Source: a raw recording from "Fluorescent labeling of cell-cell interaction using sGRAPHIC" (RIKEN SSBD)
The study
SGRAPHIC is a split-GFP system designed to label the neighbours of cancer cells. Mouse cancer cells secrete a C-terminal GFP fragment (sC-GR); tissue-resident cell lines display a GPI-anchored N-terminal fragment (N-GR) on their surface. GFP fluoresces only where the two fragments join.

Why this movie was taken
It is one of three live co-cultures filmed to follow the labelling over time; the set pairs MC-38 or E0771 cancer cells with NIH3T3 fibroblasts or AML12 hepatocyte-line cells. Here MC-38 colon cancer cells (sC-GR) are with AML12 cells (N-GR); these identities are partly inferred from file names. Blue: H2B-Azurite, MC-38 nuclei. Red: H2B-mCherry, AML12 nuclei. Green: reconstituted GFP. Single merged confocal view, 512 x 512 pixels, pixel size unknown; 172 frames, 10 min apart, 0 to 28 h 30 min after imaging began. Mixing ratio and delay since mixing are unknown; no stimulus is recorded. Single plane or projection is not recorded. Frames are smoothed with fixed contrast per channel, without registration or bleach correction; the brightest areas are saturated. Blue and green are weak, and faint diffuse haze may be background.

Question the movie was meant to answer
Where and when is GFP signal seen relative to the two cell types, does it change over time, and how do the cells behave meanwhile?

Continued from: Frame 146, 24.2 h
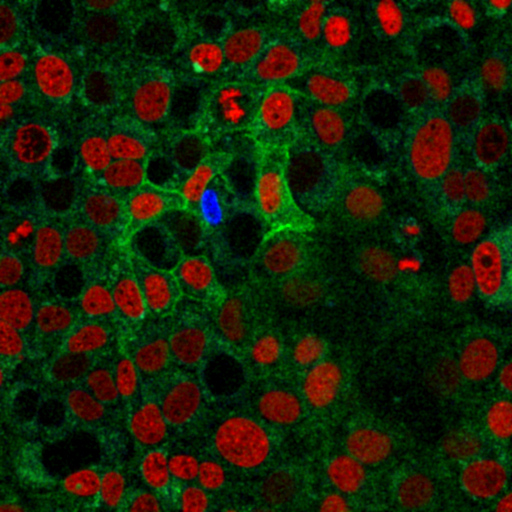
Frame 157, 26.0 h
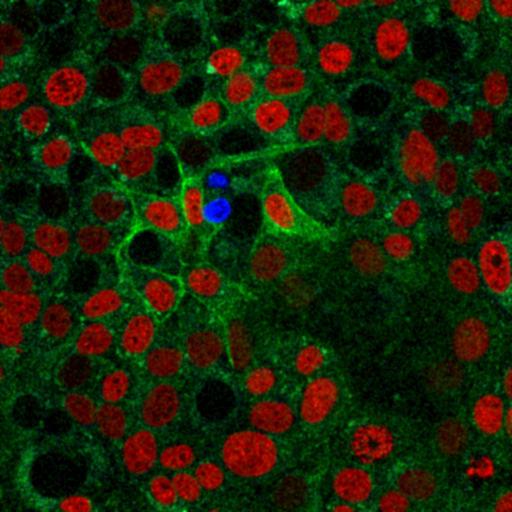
Two living MC-38 cells now sit side by side among the labelled AML12 cells. The second Azurite nucleus shows as a small profile at 24.3 h and a full-sized, textured oval by 24.7 h, without visible chromosome condensation or the compact nuclei of a recent division. It most likely moved into focus and may be the sister from the 9.0 h mitosis. It later shrinks to a small profile, probably by leaving the plane again.

The spindle-shaped AML12 cell loses its broad upper arm by 25.3 h and becomes triangular, while a long GFP-bearing process now arches over the MC-38 pair. The AML12 nucleus against them narrows between sharpened borders, probably through crowding. A labelled edge also appears beside a cluster of AML12 nuclei farther left by 24.8 h and lengthens, either a neighbour's process or wider capture of diffusing fragment.

The labelled upper-left neighbour separates its chromatids by 24.8 h; each daughter has a nucleus re-expanding by 25.3 h.

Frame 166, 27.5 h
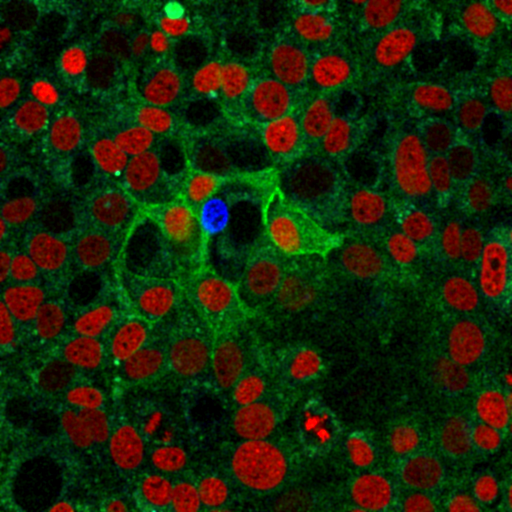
The GFP-labelled AML12 cells are reshaping around the MC-38 pair, and strong label still stays within their group. The process arching over the MC-38 cells draws back its far tip and broadens into a short sheet by 27.0 h. The triangular cell gains a sharp, spiky edge by 27.3 h. A labelled border below the visible MC-38 nucleus thickens from 26.7 h, as the flattened AML12 nucleus beside it slides upward and rounds. Membrane gathering at this contact, or capture there, could explain the thickening.

The upper Azurite nucleus is gone by 26.3 h, while the other shrinks and then regains a textured oval by 27.0 h, so both probably moved in depth.

A very bright round body appears at the upper edge by 26.8 h with no MC-38 nucleus nearby; its abrupt arrival and its fluorescence in both the GFP and Azurite channels suggest debris or a dying cell.

An upper-left AML12 cell goes from prometaphase at 26.3 h to separated chromatids by 26.8 h. A large lower nucleus condenses into a branched mass by 27.5 h, probably still congressing, though a polyploid cell with a multipolar spindle is possible.

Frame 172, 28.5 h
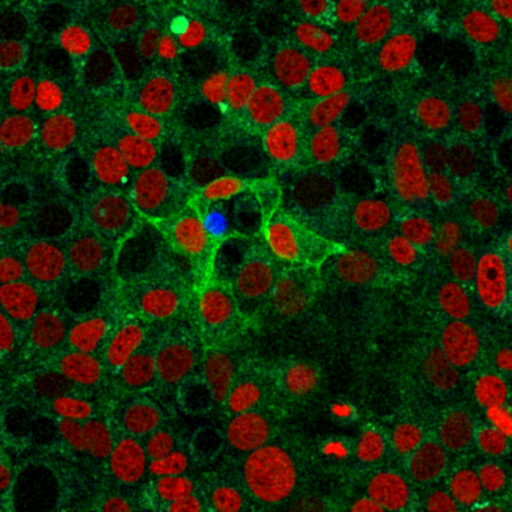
The GFP-labelled AML12 cells end the movie closing around the MC-38 cell. One AML12 nucleus moves into the overarching process and flattens from 27.8 to 28.2 h, showing that the process belongs to this cell's body. By 28.3 h labelled membrane also runs beneath the MC-38 nucleus to the triangular cell, completing a ring that encloses a neighbouring mCherry-negative compartment too. The Azurite nucleus shrinks as these borders appear, so a focus change may have exposed them. The border below it stays thick, but gathered membrane remains as likely as new capture.

The lower mitotic cell forms a single plate at 27.7 h and two chromatin sets by 28.5 h, so its spindle was probably bipolar.

Over the whole movie, strong label stays with AML12 cells within about four nuclear diameters of the MC-38 cells, supporting local capture. It rose first between about 3.5 and 6 h, in an AML12 cell the MC-38 cell had overlapped and in that cell's neighbour, then in a cell across the gap. Division and reshaping later redistributed it, and no later contact brought a burst.

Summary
MC-38 cells secrete one GFP fragment. AML12 cells hold the other on their surface by a GPI anchor, so GFP should mark AML12 cells that captured the secreted half. At 0 to 3 h AML12 cells show only weak, grainy green that also appears in the Azurite channel, so it is mostly autofluorescence. From about 3.5 h one AML12 cell near the single visible MC-38 cell exceeds the rest of the layer; it reaches twice the layer's green by 4.3 h and about 2.5 times by 6 h, while distant cells stay flat. Its neighbour follows from about 4.5 h, and a cell across the gap from about 7 h. By 10.5 h these cells carry bright edges, processes and fibres.

The label then behaves as plasma-membrane GFP: it rims mitotic cells (19.5 to 21.0 h), fills retraction fibres, passes to daughters (21.5 h) and marks borders enclosing the MC-38 nucleus by 28.5 h. AML12 cells keep dividing and moving, and the open spaces largely fill. MC-38 entered mitosis at 9.0 h and probably divided: two small Azurite bodies are visible at 10.7 h and two full-sized nuclei at 24.7 h.

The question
Largely answered for this site. Strong membrane GFP appears on mCherry-positive AML12 cells near MC-38, including some not visibly touching it, as expected for a secreted fragment. Nearly all of it lies within about four nuclear diameters. It emerges between about 3.5 and 6 h in the first cells and later in others, gradually and cell by cell, with no burst at contact; it then spreads at least partly through division and reshaping.

The exact onset is uncertain because focus shifts and split GFPs can form their fluorophore slowly after joining [PMC6342966]. With essentially one MC-38 site and no AML12-only control, causation is unproven. Distant bright puncta, the rod-shaped deposit and the bright cell pair at the right fluoresce in both channels and are probably not specific label.

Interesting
1. AML12 daughters inherit surface GFP (21.0 to 22.3 h). A labelled cell may therefore descend from a neighbour without being one now. I am confident of inheritance, not of its share of the spread. Test: track lineages in 3D while blocking division or stopping fragment supply.

2. The first AML12 cell to brighten is the one the MC-38 cell had overlapped from about 0.7 to 2.5 h; its signal rose only after they separated. Close contact may have loaded the fragment, with fluorescence lagging, or nearness alone may suffice, as the cell across the gap suggests. Confidence is moderate, from one case. Test: separate the cells by a porous membrane or start fragment secretion at a known time.

3. Labelled AML12 cells extend processes around MC-38 and appear to enclose it by 28.5 h (10.5 and 28.5 h). This could be active containment, or ordinary gap filling made visible by selective labelling. The enclosure is fairly clear in this plane; its cause is not. Test: label all AML12 membranes, and compare gaps holding MC-38, non-cancer cells or beads, in 3D.

